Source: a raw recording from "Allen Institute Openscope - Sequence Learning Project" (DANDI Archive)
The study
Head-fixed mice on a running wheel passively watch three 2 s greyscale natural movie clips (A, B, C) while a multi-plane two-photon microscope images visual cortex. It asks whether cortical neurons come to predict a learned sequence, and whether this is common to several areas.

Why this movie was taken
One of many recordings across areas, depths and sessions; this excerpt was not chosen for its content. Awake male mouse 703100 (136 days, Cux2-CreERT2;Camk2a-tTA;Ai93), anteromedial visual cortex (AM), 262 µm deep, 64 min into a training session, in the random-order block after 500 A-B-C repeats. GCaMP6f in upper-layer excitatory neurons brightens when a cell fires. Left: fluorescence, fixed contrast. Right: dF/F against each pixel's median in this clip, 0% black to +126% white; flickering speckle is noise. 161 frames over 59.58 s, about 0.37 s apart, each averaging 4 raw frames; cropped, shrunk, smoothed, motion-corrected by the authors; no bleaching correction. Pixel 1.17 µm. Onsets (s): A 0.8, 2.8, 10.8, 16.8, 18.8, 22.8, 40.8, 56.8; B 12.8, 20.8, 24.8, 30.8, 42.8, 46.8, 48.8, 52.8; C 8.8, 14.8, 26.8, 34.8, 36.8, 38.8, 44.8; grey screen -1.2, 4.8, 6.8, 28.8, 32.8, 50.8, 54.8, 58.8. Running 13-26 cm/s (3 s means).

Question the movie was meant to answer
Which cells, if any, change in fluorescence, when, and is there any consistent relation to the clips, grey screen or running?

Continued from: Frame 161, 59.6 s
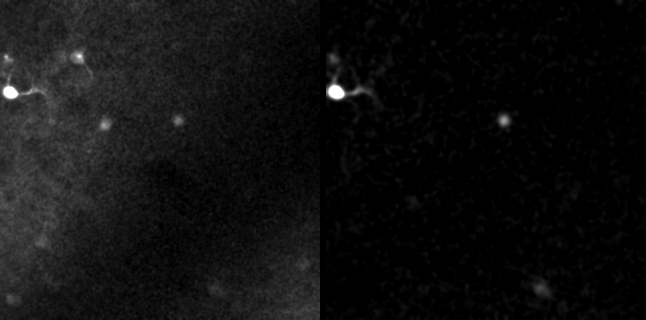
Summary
Layer 2/3 excitatory neurons in this AM patch fired sparsely, mostly a few at a time. Spikes admit calcium, which brightens GCaMP6f; in strong bursts dendrites lit up and cleared before somata. One neuron burst from 3.7 s, and its soma took until about 14.5 s to near baseline. A left-edge neuron fired often, at 4.8-6.7, 9.3, 14.9, 19.7, 22.7-24.6, 39.5 and 58.5-59.6 s; a lower-left neuron fired about nine times. Others took turns: lower-right at 19.0 s, upper-middle at 11.2, 22.0 and 51.4 s, and one beside the second bright soma at 11.9 and 27.9-29.0 s. Activity continued through the repeated C clips, then nearly stopped in the next A and B before scattered firing resumed. The second bright soma stayed flat and the tissue did not measurably shift, so most changes were not focus shifts.

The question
The movie shows which cells change and when, and most follow no clip consistently. The left-edge neuron rose early in several Cs but failed at others and also burst in A. Three weaker cells relate better. One between the first and upper-middle neurons rose in three of seven Cs (27.6, 37.6, 39.8 s), and once in grey. The cell beyond the second soma rose clearly in three Cs (9.7, 28.7, 46.5 s) and never clearly outside C. A dim soma beside the first neuron's trunk rose late in four of eight Bs. The same preferences appear in recordings of this field a day earlier and three days later; in the earlier A-B-C session the first of these answered nine of ten Cs about 0.5 s after onset. These are therefore probably real, unreliable visual responses. Across cells, 31 of 79 onsets fell 0.4-0.8 s after a screen change (about 16 expected). A right-hand neuron rose 1.4-1.8 s into three greys but also in A. Trained order gave no visible boost. Total activity did not follow running speed (3 s means, r about -0.1); other AM recordings found mixed signs, negative on average (PMC8967903).

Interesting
1. The first neuron's soma fell smoothly with a time constant of about 2.4 s, against 0.5-1 s in other cells. Slow extrusion or strong indicator buffering explains this better than extra spikes, since no new dendritic signal appeared. The difference is clear, its cause uncertain; cell-attached recording during imaging would separate spikes from clearance.

2. The left-edge neuron fired in two steps across both A-to-grey changes, with dendrites brightening again in grey. This could mean late-A drive followed by rebound or recurrent input. I am fairly sure of the renewed firing, but not of its link to the screen. Many A-to-grey trials, with faster imaging and varied grey duration, would test it.

3. At 4.5-4.8 s a patch below the first neuron brightened along one of its dendrites. It is soma-sized and brightened again at 42.8 s, when the first neuron was silent, so it is probably another cell, not a dendritic spike. Confidence is moderate; volumetric imaging would settle it.

